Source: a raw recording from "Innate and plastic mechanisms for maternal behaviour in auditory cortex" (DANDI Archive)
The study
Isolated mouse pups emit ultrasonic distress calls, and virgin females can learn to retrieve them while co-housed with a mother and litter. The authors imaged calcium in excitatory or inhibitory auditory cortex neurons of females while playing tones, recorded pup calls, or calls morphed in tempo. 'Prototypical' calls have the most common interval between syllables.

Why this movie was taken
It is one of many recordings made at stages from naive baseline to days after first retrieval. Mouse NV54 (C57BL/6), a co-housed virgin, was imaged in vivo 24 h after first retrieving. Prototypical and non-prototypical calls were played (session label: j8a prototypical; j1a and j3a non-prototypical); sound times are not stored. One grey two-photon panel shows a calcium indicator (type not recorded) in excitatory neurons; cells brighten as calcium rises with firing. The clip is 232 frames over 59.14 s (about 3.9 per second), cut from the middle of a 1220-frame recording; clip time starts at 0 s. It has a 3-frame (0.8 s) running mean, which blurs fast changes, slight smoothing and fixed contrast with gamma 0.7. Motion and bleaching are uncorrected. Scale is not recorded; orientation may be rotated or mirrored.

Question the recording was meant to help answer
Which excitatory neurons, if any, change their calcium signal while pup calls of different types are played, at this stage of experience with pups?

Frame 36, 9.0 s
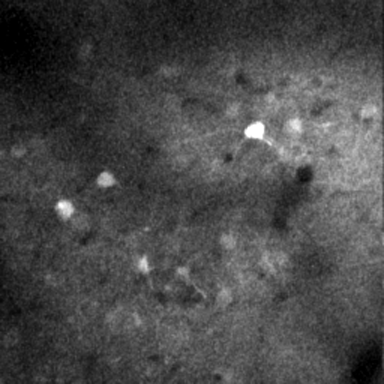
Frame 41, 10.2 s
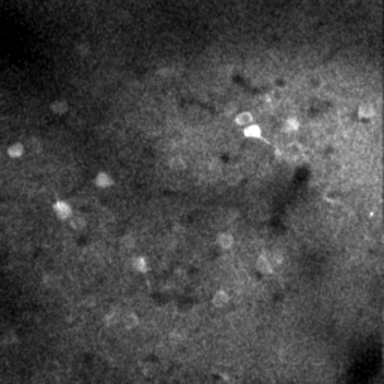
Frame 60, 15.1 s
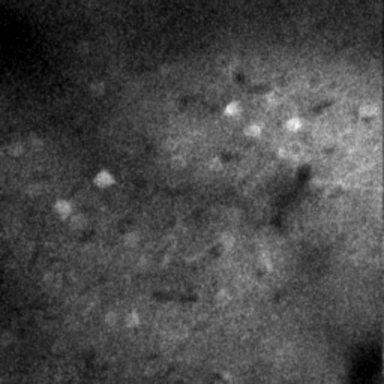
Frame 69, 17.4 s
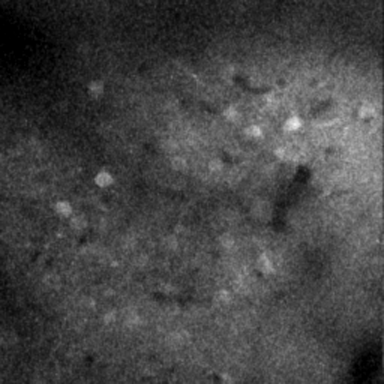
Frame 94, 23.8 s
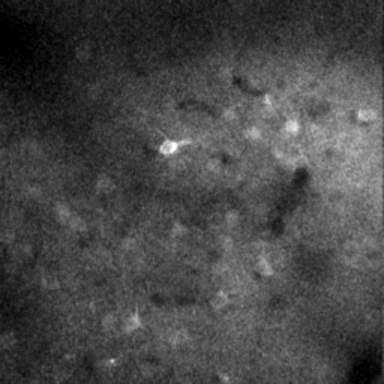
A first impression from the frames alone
Roughly 10 s slots run strong, moderate, none, strong, moderate: a possible cycle of three. Seen: rises at about 8.2, 18.3, 38.9 and 49.5 s, with no rise near 28.6 s. Sizes are also ordered: the first and third bursts reach the display limit, while the second and fourth rise clearly but stay below it. On a grid of about 10.3 s this reads strong, moderate, none, strong, moderate, a repeat of about 31 s. The session label names three calls (j8a, j1a, j3a), so a fixed rotation of three sounds with a graded preference would give this pattern. The earlier notes treat the gap as a single miss and do not use the burst sizes. Alternatives are an internal rhythm, adaptation or chance; only five slots are covered.

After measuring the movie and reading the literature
One cell's call responses may repeat every third slot
One auditory cortex cell in a mouse that had learned pup care bursts on a fixed 10.3-second beat shared by three recordings, and its burst size and shape tend to repeat every third beat, as would happen if three sounds were played in rotation, although the sound times were never available to check.

What cannot be tested comes first: sound times are not stored and only 232 of 1220 frames are here, so neither the call order nor the first reader's forecast for 60-80 s could be checked. Everything below concerns one cell in one mouse.

Virgin mice learn through co-housing to respond to pup calls, and the study asks how auditory cortex cells represent different calls. Here one excitatory neuron rises at 4 of 5 fully covered slots, with mean responses 1.32, 0.51, 0.01, 1.30 and 0.53. A partly covered sixth slot, three before the silent one, was also weak or absent. Strong bursts are clipped by the display and moderate ones partly so; unsaturated pixels keep the order.

The useful addition is two other recordings of the same field. The same cell rises in 12 of 12 covered slots there. Counting rises without any grid window, those above 0.3 fall within four frames of a 40.2-frame grid in 4 of 4, 6 of 6 and 5 of 7 cases, and the phase from recording start is shared (p = 0.0035; 0.035 with small rises included). A beat that restarts with each recording argues for playback and against an internal rhythm. It is seen in 2 of 5 other movies, both from this field. Small off-grid rises also occur: 4 of 8 in the main clip at the low threshold.

Is there a cycle of three? The main clip alone cannot beat p = 0.067, and it suggested the idea. In the sister recordings alone, similarity is greatest at lag three in all 16 settings tried, with p from 0.001 to 0.087; 6 settings, all with unsaturated pixels, miss 0.05, and lags one, two and four show nothing. Clipping makes strong bursts look alike, so the weaker values are the safer ones. Successive sizes are also negatively related in all three recordings, which adaptation would give, though with four pairs each.

I put playback-locking at about 93% and a three-sound rotation with graded preference at about 62%. Chance ordering is the main rival, adaptation next. Running mean, excerpting and projection could not make the beat: a three-frame average blurs 0.8 s against a 10.3 s period, there is no projection, and the ring stays flat. The excerpt does limit each class to about two repeats, so it could produce an apparent cycle by chance.

The source paper could not be opened; its abstract makes call-driven activity expected. The nearest opened paper, PMC5830453, found pup-call-tagged neurons in mothers responding similarly to all pup calls. What is left as new is one cell that may skip one of three calls. Which call, and whether order or biology explains it, needs the stimulus log.

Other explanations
1) Chance ordering of variable responses to one sound or a random order: about 25%. For: two repeats per class; sizes also vary in the prototypical recording (0.58-1.41); main alone p = 0.067. Against: sister-only lag-3 result, absent at other lags.
2) Adaptation or recovery: about 10%. For: successive sizes are negatively related in all three recordings (r -0.45, -0.58, -0.50; four pairs each, pooled r -0.22), though some negative bias is expected with so few. Against: 12 of 12 covered sister slots give a rise at the same interval (one, slot 20 of the morphed movie, mostly about 1 s late), and class-specific onset delays are not expected.
3) Internal or breathing-like rhythm: about 3%. Against: shared phase from recording start.
4) Arousal or movement evoked by each sound: behaviour is not stored; only this cell locks in the main field. Not excluded, low.
5) Motion, focus, bleaching, saturation: under 2% for the bursts; saturation does inflate the lag-3 similarity.

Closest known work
Nearest opened: PMC5830453 (passages read). Same: single A1 neurons tested with several pup calls in females with pup experience. Differs: electrophysiology; pup-call-tagged neurons in mothers respond similarly to all pup calls. Left as new: one cell in one mouse with no response in one of three slot classes, if the classes are calls.
Source paper PMC7677212: not openable; abstract via the record. Same: excitatory responses to prototypical and other calls. Differs: it describes generalised responses across the population.
PMC2214813 (passages read): sparse sound responses in unanesthetised rat auditory cortex; fits one locked cell among many. No pup calls.
PMC8387235 (passages read): pup-call responses in virgin auditory cortex rise during co-housing; no call-by-call single-cell selectivity in the passages seen.
PMC13321355 (passages read): brain-wide pup-call responses; not single-neuron call preference in the passages seen.
PMC11538960 (search opening only): two-photon responses to ultrasonic syllables in young mice.

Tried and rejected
Population lag-3 similarity without this cell: none (main r -0.20 and -0.16; others mean 0.06). Rayleigh locking of all detected events to the grid: not significant in any movie. The grid-response map does find this cell above every phase shift in all three recordings, so locking is detectable. Control cells give p <= 0.07 in 4-8% of cases, as expected.
Withdrawn as headline evidence: the three-movie combined lag-3 p (0.001 and 0.0002; 0.009 and 0.003 unsaturated), because it includes the movie that suggested the idea; and the vector strength of 0.98, because onsets were searched near the grid. The unwindowed value is 0.60, 0.85 or 0.99 by threshold.
Rejected: treating the prototypical recording as a one-call control (caption says calls, no label); naming slots as calls. The predictions for 60-80 s lie outside the clip.

